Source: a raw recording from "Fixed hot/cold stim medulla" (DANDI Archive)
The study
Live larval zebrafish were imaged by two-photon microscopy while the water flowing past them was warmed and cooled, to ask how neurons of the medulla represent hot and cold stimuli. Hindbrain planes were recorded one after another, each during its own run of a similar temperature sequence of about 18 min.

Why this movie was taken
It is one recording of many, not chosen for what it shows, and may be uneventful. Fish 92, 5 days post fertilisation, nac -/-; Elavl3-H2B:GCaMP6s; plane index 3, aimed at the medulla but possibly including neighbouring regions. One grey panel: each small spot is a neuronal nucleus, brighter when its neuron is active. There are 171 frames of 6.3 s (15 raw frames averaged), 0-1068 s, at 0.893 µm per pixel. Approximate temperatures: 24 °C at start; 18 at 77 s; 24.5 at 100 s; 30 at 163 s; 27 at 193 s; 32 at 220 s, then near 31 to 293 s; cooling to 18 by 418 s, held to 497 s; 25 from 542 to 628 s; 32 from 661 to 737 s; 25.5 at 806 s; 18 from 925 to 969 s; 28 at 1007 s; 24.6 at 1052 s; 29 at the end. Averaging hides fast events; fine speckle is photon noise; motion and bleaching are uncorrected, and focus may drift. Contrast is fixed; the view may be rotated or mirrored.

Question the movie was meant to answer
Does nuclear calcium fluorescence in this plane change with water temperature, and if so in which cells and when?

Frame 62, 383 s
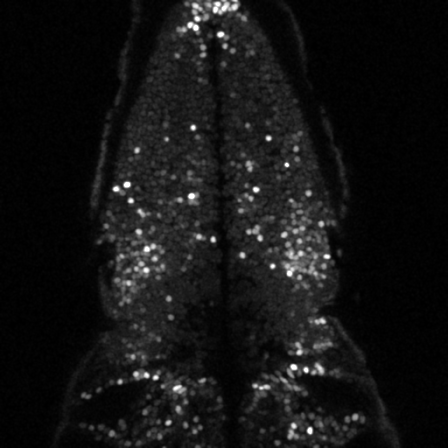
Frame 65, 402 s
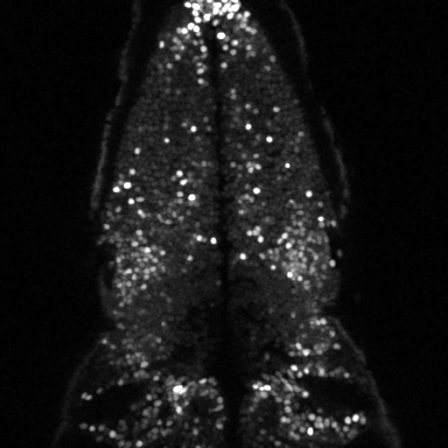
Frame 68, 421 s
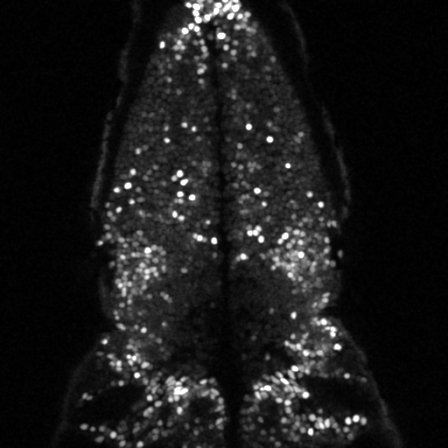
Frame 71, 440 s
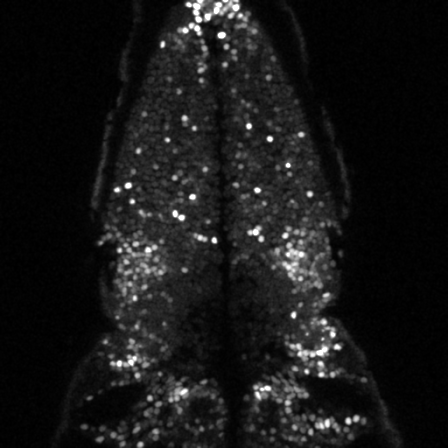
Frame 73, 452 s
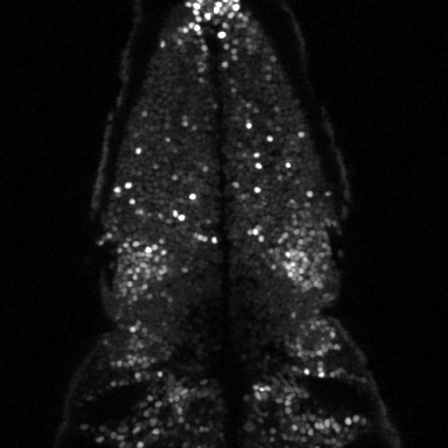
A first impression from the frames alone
A rostral population joins strongly in only one of three coolings to 18 °C. Frames show: at 396-440 s the rostrolateral ring, the opposite row and a dense fan of rostral nuclei become among the brightest cells in the plane, then fade by 452-477 s while the water stays at 18 °C. At 50-88 s and 924-942 s the water reaches or nears the same temperature and the lateral cold groups respond strongly, yet the ring stays dim and the rostral fan rises only modestly. Inference: these cells do not report cold level. They may need a large fast fall from heat (31 to 18 °C in about 2 min, against 24 to 18 °C or a slow staged descent), or a one-off arousal or motor state. Some may be cerebellar. The spindle shape of the recruited nuclei could mean young or migrating neurons, which would make thermal activity in them unusual.

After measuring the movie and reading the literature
Some fish neurons answer mainly the biggest cooling
In one young zebrafish, 67 of 102 brain cells in a front ring and fan fired at least one and a half times more strongly when water fell about 12 °C to 18 °C than in either of two falls of about 6 °C to a similar temperature, and the group quietened while the water stayed cold.

The tests that would settle the cause, shuffled falls of different size and a tail record, cannot be run on these files. What follows is a confirmed response pattern with an inferred cause.

The first reader saw a rostral ring and fan light up in one of three coolings to 18 °C. That is real. Of all 102 nuclei detected in fixed ring and fan regions, 67 answered the second cooling over 1.5 times more than either other; among lateral cold cells it was 17 of 68. The rostral signal then halved in about 20-25 s though the water stayed at 17.8 °C. It is a preference, not an all-or-none switch: 35 of 102 lack it, and in a second plane the fan gives about half its peak in the other coolings.

Processing is unlikely to have made it. The frames come from one optical plane with no projection; 15-frame averaging hides fast events but treats all coolings alike, and contrast is fixed. Focus could have done so, but after registration the fine rostral pattern matches across coolings at about 0.8. The same focus check is lacking for the second plane. All 171 frames were measured.

The ring and fan repeat in the one other movie with that view. A class of nuclei preferring the second cooling appears in all five usable runs, 440 nuclei against 62 and 66 for the other coolings. That is two fish, one of them not matched to the ring and fan, and in plane 15 the class is not rostral.

The second cooling started near 31 °C, not 24 °C, so it was twice as large. Comparing present temperature with its running average over one to two minutes, above a threshold, explains the unselected ring and fan better than cold level, including when carried to the second plane. Lateral cells fit with a lower threshold.

Several results go against this simple account. The ring answers the third cooling less than the first, the reverse of the prediction, and in the second plane it answers a warm 32-to-25.5 °C cooling more than the third. Half-maximum falls near 25 °C in one fish and 20 °C in the other, and in fish 92 the second cooling was also slightly the fastest. Recent heat, speed and order stay open. So does a movement triggered by the fall: one frame of fish 94 in that cooling looks streaked, and my blur measure missed it.

Cerebellar identity and youth of the spindle-shaped nuclei are untested. The record names no response types. The nearest paper opened reports slow-cooling and cold-excited clusters under random heating; the comparison of large and smaller falls is what I did not find in the passages read.

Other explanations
1. A motor, struggle or arousal state that the large fall triggers (about 25%; may coexist). Not testable: no tail record came with the files. For: broad and bilateral; fish 94 plane 5 frame 58 (about 358 s, in cooling 2) looks streaked as by movement, and my blur measure did not flag it, so that measure is insensitive and its negative result counts little. Streaks also appear outside cooling 2 (plane 0 frame 10, a check, flagged; fish 94 plane 12 frame 40). Against: mean image step in the main movie is lowest in cooling 2 (0.23 against 0.53 and 0.42 px). A single chance event is unlikely, as the preference recurs in 5 of 5 usable runs.
2. Priming by recent heat (not separable; part of the 60% if it acts with fall size). For: the plane-0 ring response to the 32-to-25.5 °C cooling exceeds that to cooling 3. Against as sole cause: that cooling follows heat directly but gives 6-44% of peak. No dedicated priming model was fitted.
3. Speed of cooling (about 5%), see (d) above.
4. Order (about 5%): the sequence was always the same, so not excluded.
5. Cold level alone (under 2%), by coolings 2 and 3 and by the decay.
6. Focus, drift, saturation, window length (about 3%); focus unverified in plane 0.
7. Young or migrating neurons, or cerebellar identity: elongated nuclei seen, no marker or atlas; cannot tell.

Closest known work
PMC10310322 (Costabile et al. 2023, eLife; opened): nearest. Same: larval zebrafish, nuclear GCaMP6s, two-photon, neurons classed by temperature receptive field; a cluster responding to cooling over slow timescales (forebrain-enriched), a cold-excited cluster in hind- and midbrain, nonlinear thermal neurons medially in rhombomeres 1-2, and a remark that its 10 s history may be too short. What is left as new: that a bilateral rostral group in these planes favours a large fall over smaller falls to a similar end temperature. That paper used random laser heat, and the passages I read do not make this comparison.
PMC12151342 (PLoS Comput Biol 2025; opened): behaviour under fluctuating heat; in the passages read, no cold hindbrain imaging.
PMC12393609 (preprint; opened): no cooling result in the passages returned.
PMC5985529 (Haesemeyer et al. 2018, Neuron; tried, not open): from memory, adapting and OFF heat cells in the hindbrain; a lead only, and it could narrow the novelty.
PMC7299501 (tried, not open): title only.
PMC10572325 (search abstract only): fly larval cold receptors burst during a fast temperature drop; another animal and cell type.

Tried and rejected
Focus loss in coolings 1 and 3 of the main plane. Saturation. Longer window for cooling 2 (equal windows across the whole plane keep the excess). Cold level. A single chance event. A temperature-times-adaptation product model (main r 0.83 against 0.95) for the cooling-2 cells; for cells consistent across coolings it did as well as or slightly better than the threshold model in four of five movies (main 0.96 against 0.94). Not rejected: speed in fish 92, heat priming, order, movement. Plane 17 discarded.

